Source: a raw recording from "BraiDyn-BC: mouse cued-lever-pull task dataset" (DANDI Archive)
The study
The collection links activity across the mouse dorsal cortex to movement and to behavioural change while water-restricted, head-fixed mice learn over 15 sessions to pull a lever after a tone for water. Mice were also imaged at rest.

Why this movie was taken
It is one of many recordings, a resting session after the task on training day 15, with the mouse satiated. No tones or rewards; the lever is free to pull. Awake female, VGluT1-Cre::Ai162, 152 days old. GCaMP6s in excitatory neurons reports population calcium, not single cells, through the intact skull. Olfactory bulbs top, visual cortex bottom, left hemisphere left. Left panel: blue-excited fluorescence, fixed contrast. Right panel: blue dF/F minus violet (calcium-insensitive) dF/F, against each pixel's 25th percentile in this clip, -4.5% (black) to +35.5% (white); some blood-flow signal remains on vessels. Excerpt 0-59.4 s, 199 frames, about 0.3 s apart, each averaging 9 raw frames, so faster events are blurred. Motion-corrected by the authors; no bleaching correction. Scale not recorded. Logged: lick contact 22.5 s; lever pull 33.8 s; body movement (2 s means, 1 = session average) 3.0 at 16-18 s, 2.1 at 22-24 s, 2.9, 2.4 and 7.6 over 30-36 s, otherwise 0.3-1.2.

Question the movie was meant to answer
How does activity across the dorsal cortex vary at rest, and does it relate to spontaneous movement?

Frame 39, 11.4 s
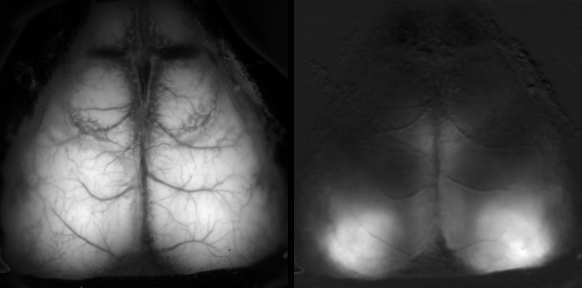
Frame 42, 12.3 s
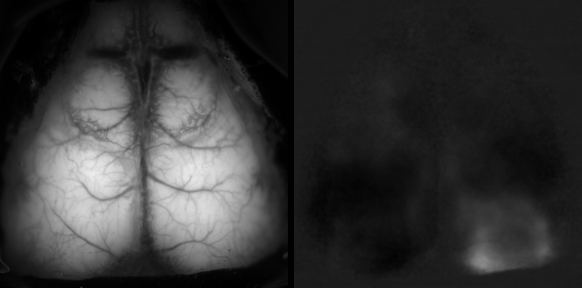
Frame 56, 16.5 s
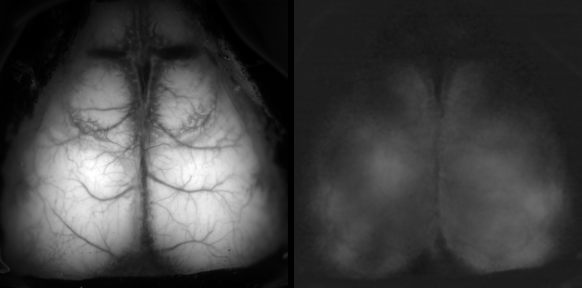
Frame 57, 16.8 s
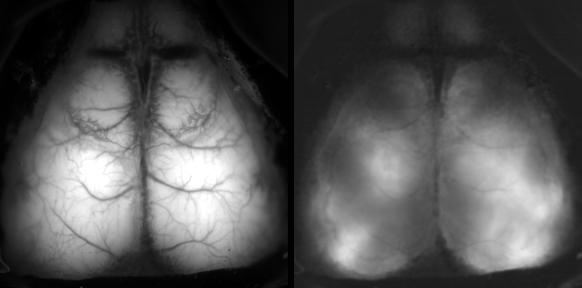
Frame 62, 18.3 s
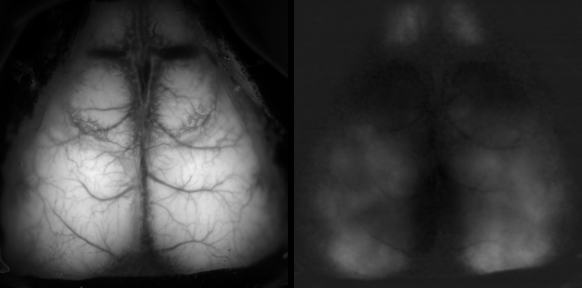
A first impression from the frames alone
Visual activity repeatedly starts centrally or laterally and ends at the posteromedial edge. Seen in frames: in the right hemisphere the brightest early visual point is central to lateral (11.4, 22.5, 30.3-30.6 s), while the late remnant of each event sits posteromedially (rim at 12.3 s, 23.7-24.0 s, broad posterior band by 32.1 s). The 28.8 and 47.4 s activations also favour the posteromedial part. The left visual focus also seems slightly more medial late (18.3, 23.7-24.0, 32.1 s) than early (11.4, 30.3 s). The notes report the rim at 12.3 s and right outlasting left, but not a common direction across events. Established: mouse V1 is retinotopic and ringed by higher visual areas. Inference: this could be a travelling wave across V1, hand-over from V1 to medial higher visual areas, or a shift of visual drive across the retinotopic map after an eye or body movement. Positions were judged by eye from contact sheets.

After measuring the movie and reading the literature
Visual cortex activity fades last at its edge
In one resting mouse recorded in the dark, all eight timed bursts in the right visual cortex faded later along its rear inner edge than in its centre, usually by under a fifth of a second, but they did not begin in one fixed place and the pattern did not clearly repeat in other recordings.

Tests that the interpretation needs could not be run: 30 Hz timing, retinotopic or atlas borders, and eye tracking. The test that could be run, repetition in other movies, came out largely against it. What follows is a pattern seen in one clip; its cause is untested.

The first reader proposed that visual activity repeatedly begins centrally or laterally and ends at the posteromedial edge. The second half holds in the right hemisphere: in 8 of 8 timed events the edge reaches half-fall after the centre, and this survives three thresholds, blue fluorescence alone and violet regression. It is plain to the eye after the 11.4 s burst, when the centre has fallen to 3 % and the edge is still at 13 %, and after 22.5 s. Only 4 of 8 lags exceed 0.15 s, half a frame interval. The boxes were chosen after seeing the data.

The first half does not hold. The edge rises after the centre in only 5 of 8 events, by a median of 0.05 s. The 30 s event begins centrally; the 11.4 and 33.9 s events rise together; the 5.7 s event runs the other way and the 8 s event stays central. On the left there is no reliable order: 7/10, falling to 4/10 after violet regression. Matched-amplitude maps share almost no common pattern across events (r about 0.06).

No other movie repeats it clearly. The same mouse before training leans the same way (8/11 right, 8/10 left), but with medians of 0.03-0.05 s. The task movie is mixed, GC#127 gives 5/9 and 4/9, and GC#52 has too few events.

Motion is excluded (at most 0.04 px). Blood flow does not explain the right-hemisphere order but may explain the left one. Averaging nine raw frames cannot delay one region but hides fast spread; a one-minute excerpt may be unrepresentative.

The best account, which is inferred, is near-simultaneous activation with a pattern that varies from event to event, plus slower or renewed rim activity in some. At 12.3 s the remnant is a ring, not a front, and the mixed onsets disfavour a centre-to-edge wave. Slower decay in higher areas fits known longer timescales but should have repeated more evenly. Visual drive after an eye movement is unlikely in darkness behind a light shield; a non-visual saccade signal remains open.

In the passages searched, the dataset paper does not describe this. The nearest paper I opened, PMC5550430, tests standing against propagating events in visual cortex, in induced seizures. What is left as new is an offset order in one hemisphere of one clip, so interest is low.

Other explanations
1) Slower decay in higher areas or peripheral V1, a fixed tissue property (about 20%). For: 8/8 sign in right at all thresholds; weak lean in the same mouse's earlier rest (8/11, 8/10); longer timescales in higher areas (PMC11373856). Against: lag varies from 0.05 to 0.51 s, is 4/10 on the left after regression, and is 5/9 and 4/9 in GC#127.
2) Travelling wave from centre to posteromedial edge (about 10%). For: 30-31 s event, both onset and offset later. Against: together at 11.4 and 33.9 s, reversed at 5.7 s, ring at 12.3 s. A crossing much faster than one 0.3 s frame cannot be excluded.
3) Eye-movement-driven shift (about 5%). Against a visual drive: darkness, light shield, cameras with a filter centred at 850 nm. A non-visual saccade signal is untested; eye video was not available.
4) Blood-flow residue (about 3% as full account). For: violet dips to -5 to -6 % in centre/lateral versus about -3.5 % at PM edge in the 31 s event; on the left the order disappears after regression (7/10 to 4/10). Against: right stays 8/8 after regression; tiny violet difference at 12 s.
5) Motion, edge or light scatter (about 1%): shifts at most 0.04 px, PM-box brightness 107/255.
6) Epileptiform events (about 1%): published ones are brief, stereotyped and usually weak or absent in visual cortex (PMC5604087); most here are longer and variable. No field potential was recorded.

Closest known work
Nearest: PMC5550430 (opened): wide-field events in awake mouse visual cortex tested as standing versus propagating; interictal events fit standing waves. Same: region, method, question. Differs: drug-induced seizures, with retinotopy. Left as new: only the offset order in spontaneous events at rest, 8/8 in one hemisphere of one clip.
PMC6510533 (opened): ongoing activity is largely bilateral but less so in monocular V1. Differs: correlation, not offset order.
PMC11373856 (opened): longer timescales up the mouse visual hierarchy, spontaneous included. Predicts slower decay outside V1. Differs: spikes, grey screen.
PMC5401891 (opened): slow-wave motifs between areas from anaesthesia to waking; voltage indicator.
PMC5883328 (opened): arousal affects V1 and LM differently; voltage indicator.
PMC5218535 (opened): layout of areas round V1; anatomy only.
PMC5604087 (opened): aberrant events in GCaMP6 lines; rival.
PMC9534749, PMC10506534, PMC8385384 (abstracts only): saccade signals; wide-field flow mapping.

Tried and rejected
- Thresholded centroids: small shifts, no consistent medial direction on the left.
- Late-minus-early maps at matched half amplitude over all events: pairwise r only 0.06 right, 0.08 left in main, so no common pattern. Against the reading.
- Half-rise/half-fall timing, seven directions as internal control, three thresholds by three corrections. A check's output was cut off within GC#127 right; its left counts come from a check.
- Some single lags (-3.39 s at left f137; 1.63 s in the pre-training movie) are detection failures in overlapping events, so I relied on signs and medians.
- Boxes were chosen after seeing the clip, so 8/8, p=0.008 is optimistic.
- AVERAGING AND EXCERPTING: averaging nine raw frames applies to all pixels alike, so it cannot make one region later, but it hides fast propagation and makes lags under 0.15 s uncertain. The one-minute excerpt could have caught an unrepresentative run of events; the other movies suggest this matters. The violet subtraction did not create the right-hemisphere order, since blue alone shows it.
- Not runnable here: 30 Hz frames, atlas/retinotopic alignment, eye video, remaining resting sessions.

